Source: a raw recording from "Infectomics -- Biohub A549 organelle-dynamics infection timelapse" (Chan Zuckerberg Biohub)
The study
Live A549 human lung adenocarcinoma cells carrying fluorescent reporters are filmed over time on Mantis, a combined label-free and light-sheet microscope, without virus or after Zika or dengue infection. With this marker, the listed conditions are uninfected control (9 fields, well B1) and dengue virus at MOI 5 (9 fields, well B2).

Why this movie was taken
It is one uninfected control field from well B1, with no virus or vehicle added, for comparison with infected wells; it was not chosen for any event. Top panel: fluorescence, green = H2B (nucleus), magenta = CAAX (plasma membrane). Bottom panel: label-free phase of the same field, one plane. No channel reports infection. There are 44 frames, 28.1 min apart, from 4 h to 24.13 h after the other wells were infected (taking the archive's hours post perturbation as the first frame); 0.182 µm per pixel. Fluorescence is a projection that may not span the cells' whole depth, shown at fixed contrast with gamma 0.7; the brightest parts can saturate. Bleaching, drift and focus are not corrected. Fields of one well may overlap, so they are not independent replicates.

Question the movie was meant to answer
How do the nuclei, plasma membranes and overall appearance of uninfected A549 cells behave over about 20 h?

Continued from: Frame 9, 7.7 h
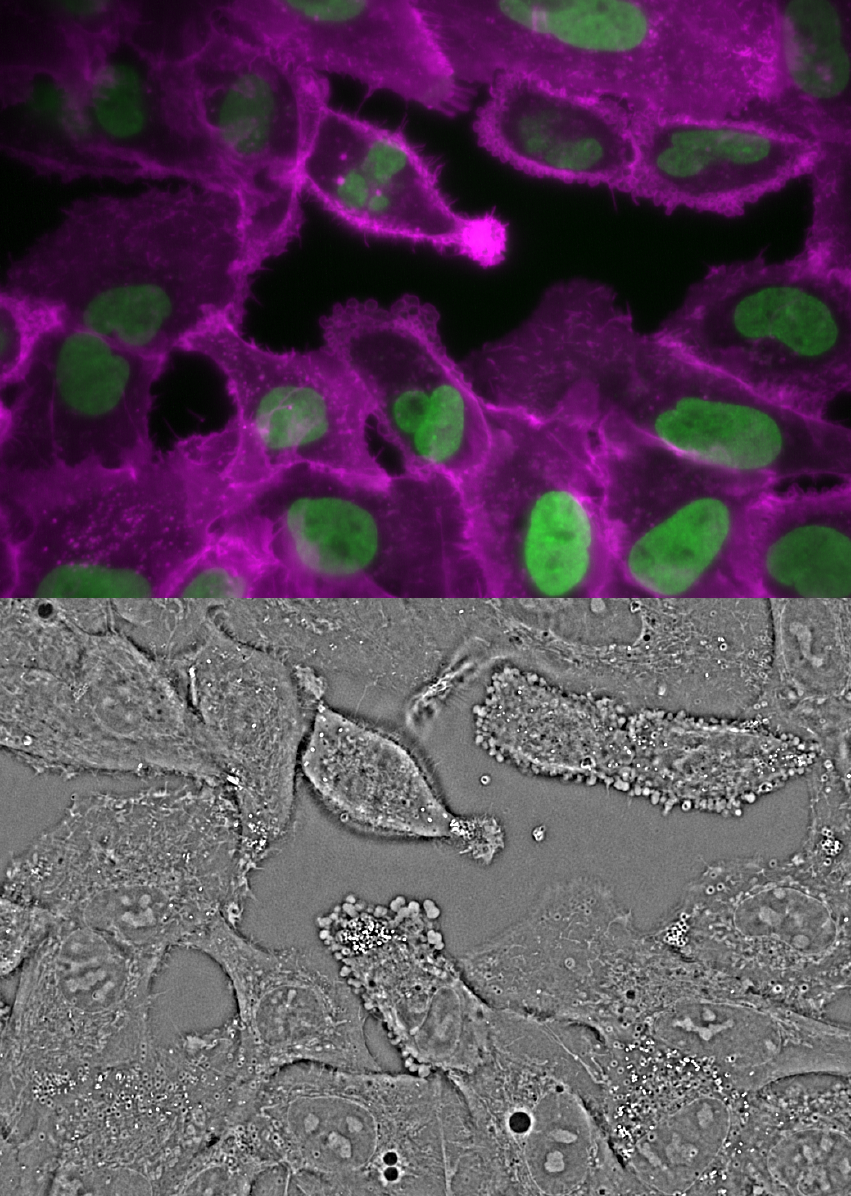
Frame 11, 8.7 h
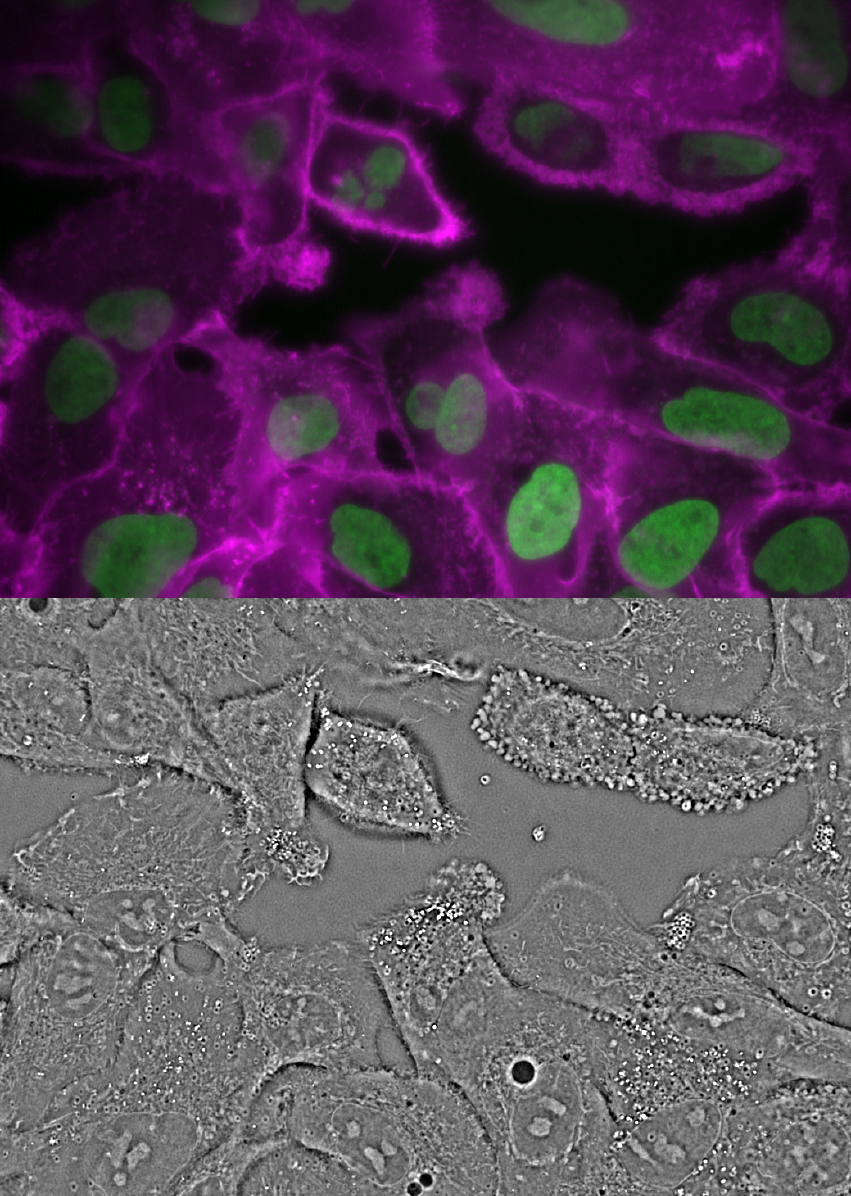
The bilobed cell has come out of its blebbing state and spread. Blebs still crowded its front at 8.2 h, but by 8.7 h its sides are smooth and flat, and its granules stream toward one narrow arm ending in folded membrane. A fall in actomyosin tension, with the cortex reattaching to the membrane and new adhesions forming, would explain the switch. Its two chromatin lobes remain intact and uncondensed, so blebbing was again reversible, which is strong evidence against early death.

The angular cell's spindle shape was brief: its membrane-rich knob withdrew to a spiky tip by 8.2 h, and the cell is now a shorter, taut quadrilateral along its left-hand neighbour. That neighbour has extended downward into the gap, ending in a similar granule-rich, folded tip. The angular cell's chromatin bodies persist.

The small gap at left is nearly closed, probably by the cell below, whose nucleus has moved toward it. The upper pair still bleb; no mitosis is evident.

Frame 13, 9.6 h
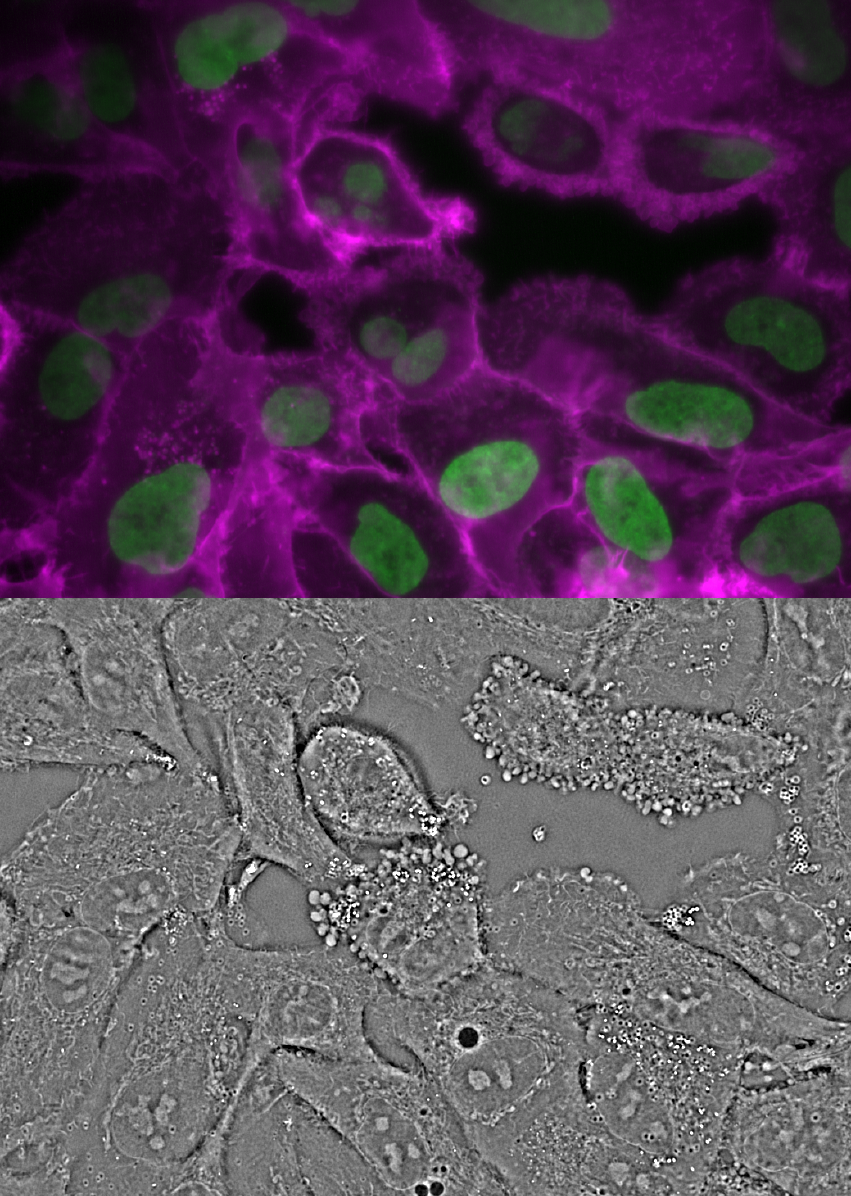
The bilobed cell has advanced across the narrow end of the central gap and returned to blebbing. By 9.1 h its arm touched the angular cell's lower tip and its flanks were still smooth. By 9.6 h the arm has merged into a broad front, with the largest blebs on the edges facing open space and smaller beads along neighbour-facing borders. This second episode, with two uncondensed lobes intact, supports cycling between spreading and contractile states. Contact with the angular cell may have triggered it, but earlier blebbing arose without that contact.

Together with the angular cell's left-hand neighbour, it has cut off a small pocket of bare substrate from the main gap. The bright-nucleus cell has spread into the space behind it, its nucleus turning, so the sheet stays closed as cells move forward.

The angular cell ruffled strongly along its lower side at 9.1 h and has since become more rounded; its separate chromatin bodies persist. The small gap at left has closed, and the upper pair still bleb.

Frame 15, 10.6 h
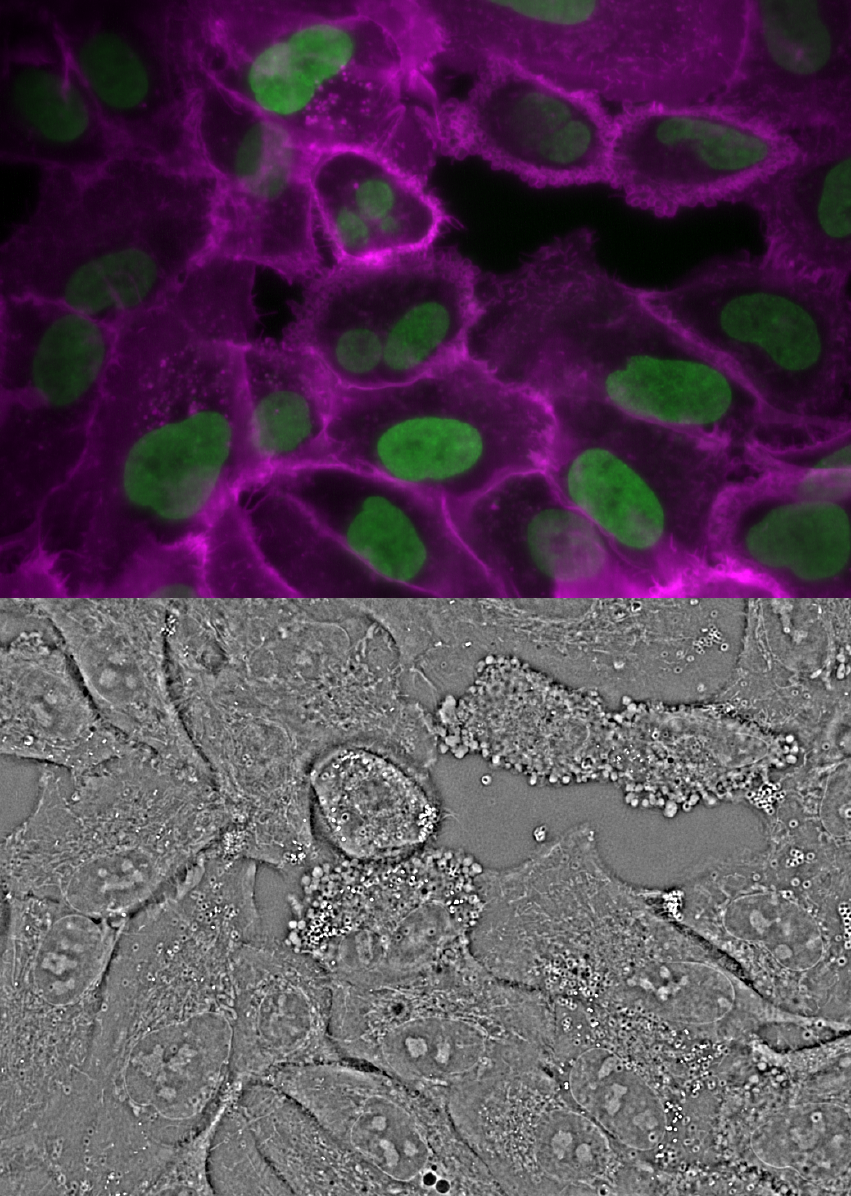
The sheet is closing over the central gap from two sides. The large cell beside it first raised a tuft of folded membrane at 10.1 h, then spread a flat, pointed lamella into open substrate by 10.6 h, again suggesting that folded membrane can be re-laid as adhesions form. The upper-left cell, carrying a bright two-lobed nucleus, has moved forward and now meets the blebbing pair, sealing the gap's upper arm. The small pocket has also narrowed.

The bilobed cell still blebs, with granules toward its upper front and chromatin toward its rear. A narrow space now separates its two unequal bodies, so "binucleate" fits better than "deeply lobed", although a thin bridge could be missed. Failed cytokinesis or missegregation could explain this; fusion is less likely.

The angular cell withdrew its membrane-rich knob and rounded up, leaving fine strands on its underside at 10.1 h. Its chromatin bodies remain separate and uncondensed, so this is probably cortical contraction rather than mitotic rounding.

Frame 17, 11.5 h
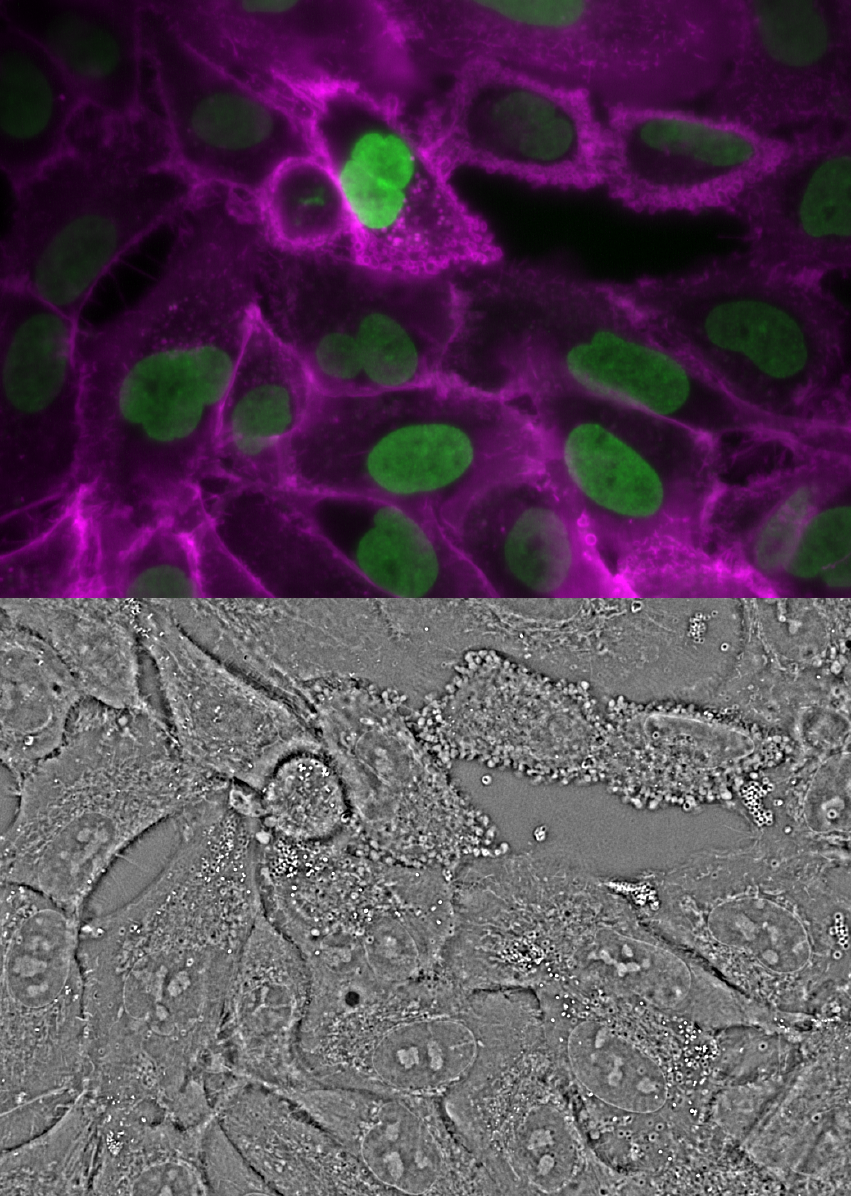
The angular cell appears to have entered mitosis, the first seen here. At 11.0 h it still held separate chromatin bodies; by 11.5 h a small, smooth, round cell beside the two-lobed nucleus holds only a thin chromatin bar, like a metaphase plate seen edge-on. Nuclear envelope breakdown, condensation and spindle-driven congression could plausibly fit within 28 min. Its ragged, faint bar may mean incomplete alignment or chromatin outside the projection; apoptotic condensation is less likely but not excluded. The rounding at 10.6 h, which I called cortical contraction, was therefore probably premitotic.

The two-lobed cell has slid past it into the central gap, first as a flat sheet, then with a beaded, blebbing front, possibly using space freed by rounding. The binucleate cell has spread flat again, its nuclei now touching, and the small pocket has closed. A new gap spanned by probable retraction fibres has opened at left, so the sheet also pulls apart.

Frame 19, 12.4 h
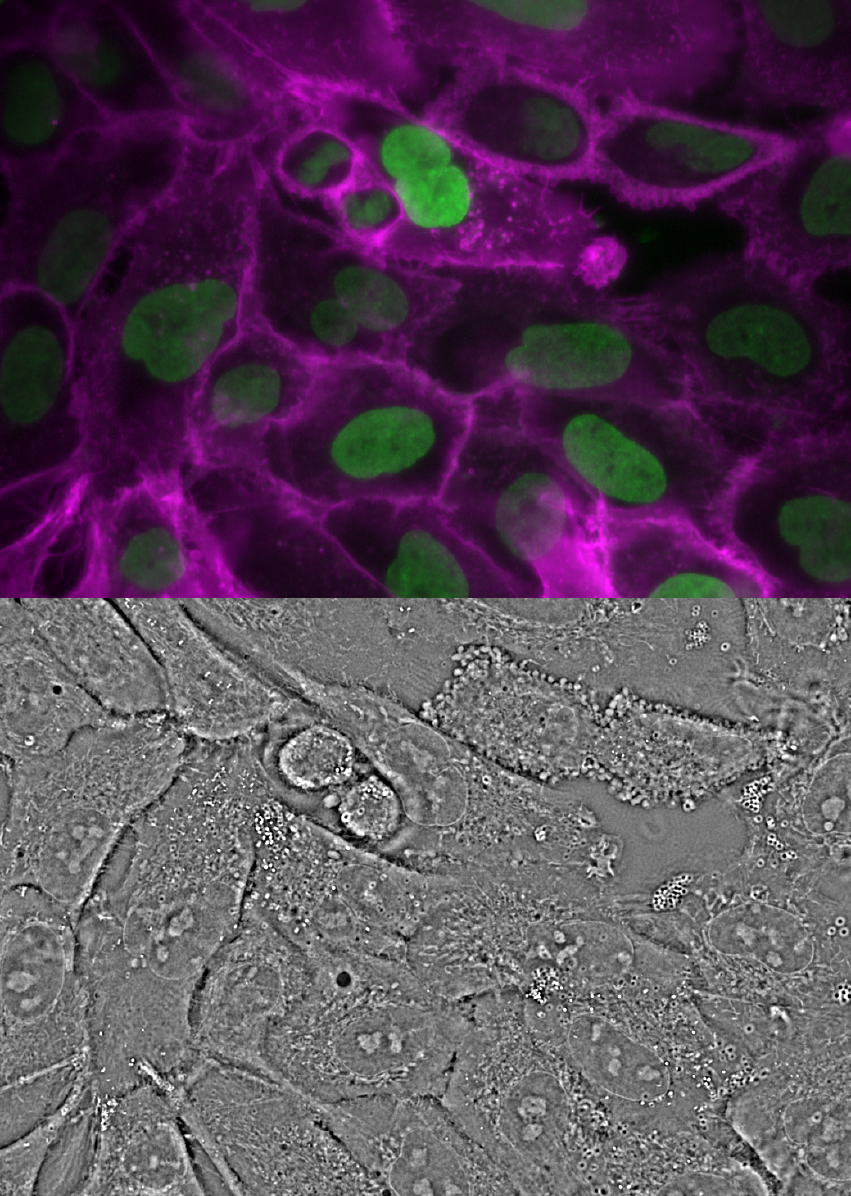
The mitotic cell has divided. At 12.0 h it was still one round cell with a tilted, ragged chromatin plate and material off the plate, consistent with chromosomes still aligning while the spindle checkpoint delayed anaphase. By 12.4 h two small, round cells sit side by side, each ringed by CAAX membrane and holding broader, paler chromatin than the plate. Anaphase, furrowing and early decondensation therefore fit within about 28 min, which rules out apoptosis as the reason for the condensed bar. The upper daughter's chromatin looks lobed and the lower one's notched, so the mother's nuclear abnormality may be passed on, though newly re-forming nuclei are often irregular. Whether abscission is complete is not visible.

The two-lobed cell has stopped blebbing and spread a flat lamella farther into the central gap, its front heaped into a fold by 12.0 h and then a compact membrane knob, so it also cycles between blebbing and spreading. The new gap at left has nearly closed, and the upper pair still bleb.

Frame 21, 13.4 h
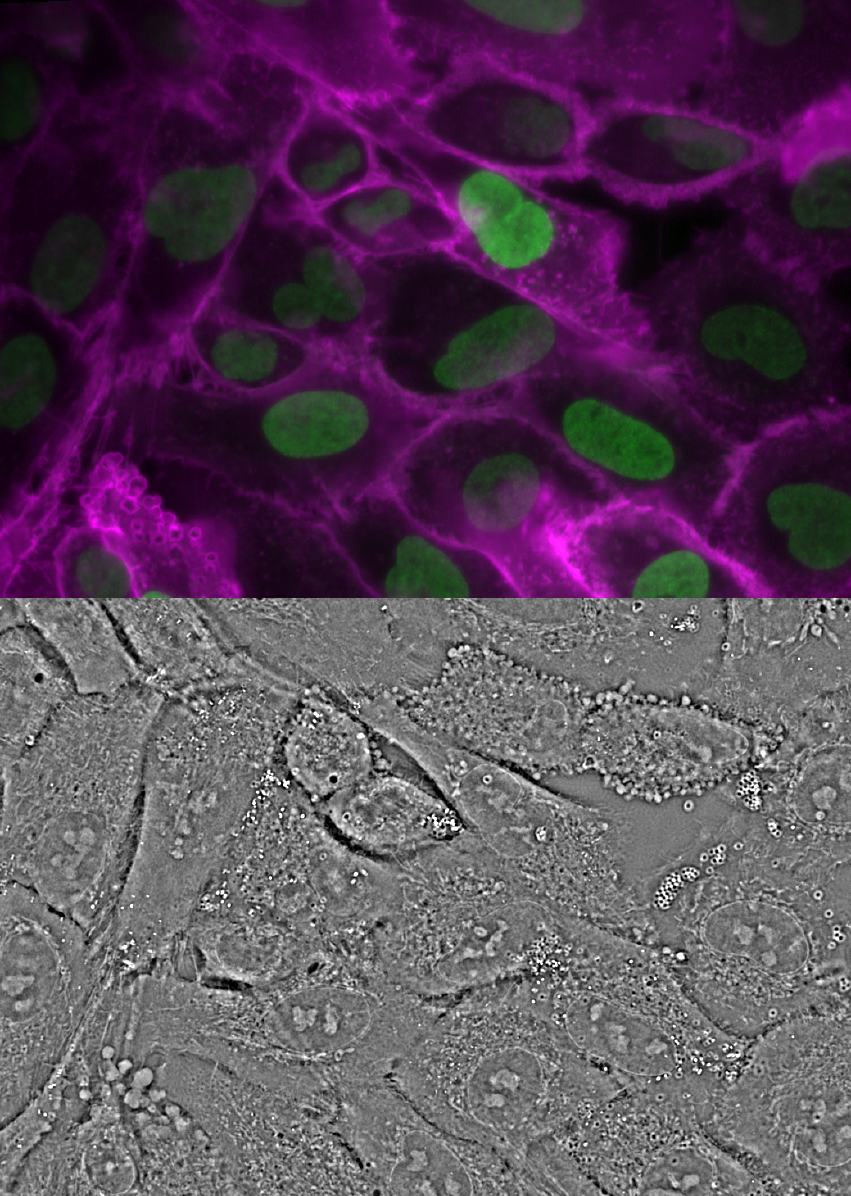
The two daughters are leaving mitosis and rejoining the sheet. By 12.9 h they had flattened from spheres into angular cells with fading phase halos; by 13.4 h the lower one is a spindle with granules at its tapered end. Cortical tension probably falls as mitotic kinase activity drops and adhesions rebuild. Their chromatin has expanded but remains elongated and waisted about an hour after division, which modestly favours inherited nuclear abnormality, though reassembly may be incomplete. CAAX membrane separates the cells; abscission remains unresolved.

At left, the cell with a large notched nucleus has moved its nucleus about 21 µm toward the daughters while its lower end withdrew. The bright-nucleus cell has shifted about 12 µm into the vacated region, so neighbours keep the sheet closed.

A lower-left cell has begun blebbing, from a few blebs at 12.9 h to a cluster of large, membrane-ringed ones. The dim, uncondensed nucleus beside the blebs lies behind its own membrane and probably belongs to a neighbour, while only the edge of a bright nucleus enters with the blebbing cell; reversible contractility is plausible, but early injury is possible. The two-lobed cell has re-laid its membrane knob as a broad front; the upper pair still bleb.

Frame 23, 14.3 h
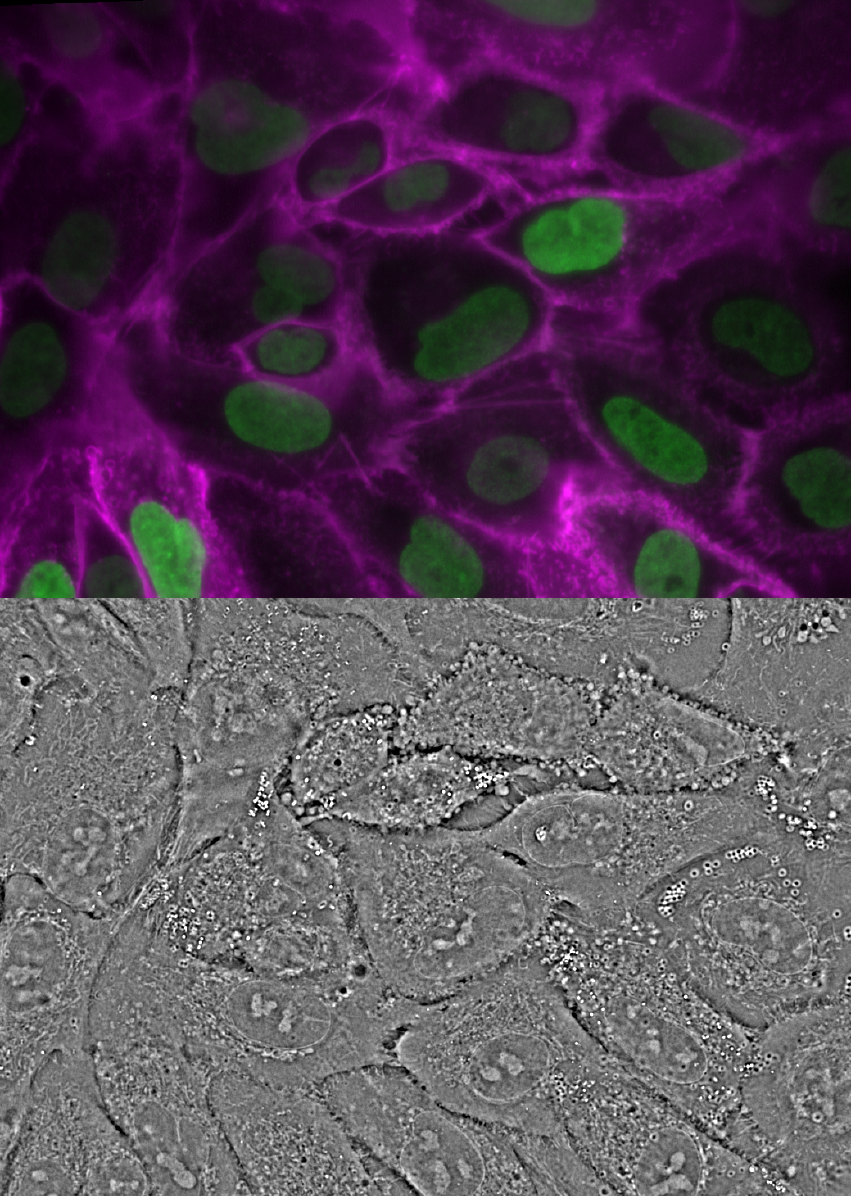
The sheet has nearly sealed the central gap. The two-lobed cell carries its nucleus about 12 µm forward and rotates it as its narrowing body tapers behind, while its thin front and the right-hand neighbour probably cover the remaining substrate. Behind it, small clefts crossed by membrane strands, probably retraction fibres, separate it from the daughters: forward pull and incomplete release of old contacts occur together.

At lower left, the large blebs shrink by 13.8 h and are all but gone by 14.3 h, leaving a taut, membrane-rich edge as the cell moves in from below and brings its bright, notched nucleus into view. That chromatin is uncondensed and the cell is migrating, so the reversal of its blebs argues against progressive injury and fits a passing rise in cortical tension.

The daughters remain separate and elongate alongside the blebbing pair, with granules at the lower one's tip. The lower nucleus has become more oval, but the upper stays waisted nearly two hours after division, so inherited abnormality now fits the upper daughter better than the lower.

